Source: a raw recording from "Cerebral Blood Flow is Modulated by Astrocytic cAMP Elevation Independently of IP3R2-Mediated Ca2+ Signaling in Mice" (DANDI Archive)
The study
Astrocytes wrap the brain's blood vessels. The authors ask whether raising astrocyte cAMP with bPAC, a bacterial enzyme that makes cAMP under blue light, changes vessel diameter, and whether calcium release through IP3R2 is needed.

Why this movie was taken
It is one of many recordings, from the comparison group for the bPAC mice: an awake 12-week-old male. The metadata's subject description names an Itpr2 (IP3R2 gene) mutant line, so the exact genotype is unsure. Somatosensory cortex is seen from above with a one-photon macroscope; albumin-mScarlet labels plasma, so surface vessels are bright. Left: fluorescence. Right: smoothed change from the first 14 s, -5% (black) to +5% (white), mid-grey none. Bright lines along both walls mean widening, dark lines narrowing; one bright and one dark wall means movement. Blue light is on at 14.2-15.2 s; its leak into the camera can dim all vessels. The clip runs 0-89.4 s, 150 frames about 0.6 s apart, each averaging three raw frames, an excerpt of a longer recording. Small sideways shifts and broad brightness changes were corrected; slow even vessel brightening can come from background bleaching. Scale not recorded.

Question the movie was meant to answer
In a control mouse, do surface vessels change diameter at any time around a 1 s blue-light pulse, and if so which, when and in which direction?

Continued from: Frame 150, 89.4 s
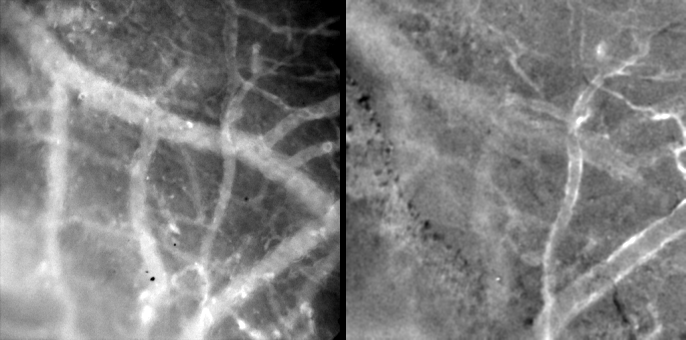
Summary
Two processes shape the albumin-mScarlet signal. Plasma and red cells share each small lumen in changing proportions, while smooth muscle tone sets the calibre of arterial vessels. Small vessels traded plasma for red cells throughout, including before the light (for example 7.2-10.2 s), sometimes nearly together (31.2, 35.4 and 41.4 s). At 14.4-15.0 s the large vessels dimmed evenly and recovered by 15.6 s, probably camera leak, and no paired wall change followed over the next several seconds. The slim vessel crossing the trunk widened for a few seconds at a time: by about 8-9% near 34 s (mainly near the trunk), 9-10% at 46.2 s, 14% at 69.0 s, probably 8% at 81.0 s, and 14-17% and still rising at 89.4 s. The lower large vessel it meets widened with it at 46.2, 69.0, 81.0 and 89.4 s (about 4, 8, 4 and 13%), while the trunk and left-hand vessels stayed within about 3%. The widening tree is probably arterial and the trunk venous. In awake mice, vasomotion is episodic, strongest at arterial walls and weakest in veins (PMC12361817), and locomotion dilates pial arteries (PMC7556878). Spontaneous muscle relaxation, perhaps with arousal or movement, is the likeliest cause here, but neither behaviour nor arousal was recorded.

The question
Partly answered. Yes, surface vessels changed diameter, but not clearly in response to light. No vessel measured left its baseline scatter (about 4% in the crossing vessel, less in the trunk) from 15.6 s through the next 10 s (18.0 s frame). The crossing vessel and, more weakly, the lower large vessel dilated at 46.2, 68.4-70.2 (69.6 s frame), probably 81.0, and 88.2-89.4 s, the strongest event (89.4 s frame); the crossing vessel alone probably widened near 34 s. Smaller paired fluctuations of about 4% came both before the light (9.0-10.2 s) and after it (27.0-28.2 s). No narrowing was convincing. Delays of about 19-73 s favour spontaneous vasomotion, but one trial with a 14 s baseline cannot exclude a late light effect. In another control recording from this same animal an artery widened at 15.0-16.2 s and recovered by about 18 s, so a brief startle or chance dilation around the pulse can occur even without bPAC. The uncertain genotype prevents conclusions about IP3R2.

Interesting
1. The crossing and lower vessels widened together again and again while the trunk did not, at irregular gaps of about 12, 23, 12 and 8 s or more (34, 46, 69, 81 and 89 s). Irregular bursts of vasomotion or repeated arousal would both fit, and the episodes grew larger overall. I am confident of the 46, 69 and 89 s events, less so of 34 and 81 s, and see no fixed rhythm. Longer recordings without light, with pupil and movement tracking, would test it.

2. The slim stem and uppermost right vessel held opposite plasma content through most of the clip, before and after the light (8.4-10.2, 55.8-61.8, 69.6-72.6 s; correlation about -0.8). Uneven red-cell partition where a vessel divides, as known at diverging capillary junctions (PMC6750893), could cause this; confidence is moderate because the coupling is loose at times. Labelled red cells and fast two-photon line scans in both arms would test it.

3. In the fine loop, the boundary between plasma-rich and cell-rich blood moved both ways, advancing at 13.2-14.4, 28.2-29.4 and 69.6-73.8 s and retreating at 26-27.6, 49-52.8 and 86.4-87.6 s, roughly in step with plasma in the stem and its branch. It may mark where two streams meet, so it gives no flow direction. Red-cell-rich blood moved outward along the branch (87.0-87.6 s) toward a rounded lumen rimmed with plasma, suggesting unmixed entry into a vein. Confidence is low to moderate. Faster imaging of labelled red cells, with an arterial marker, would settle direction.

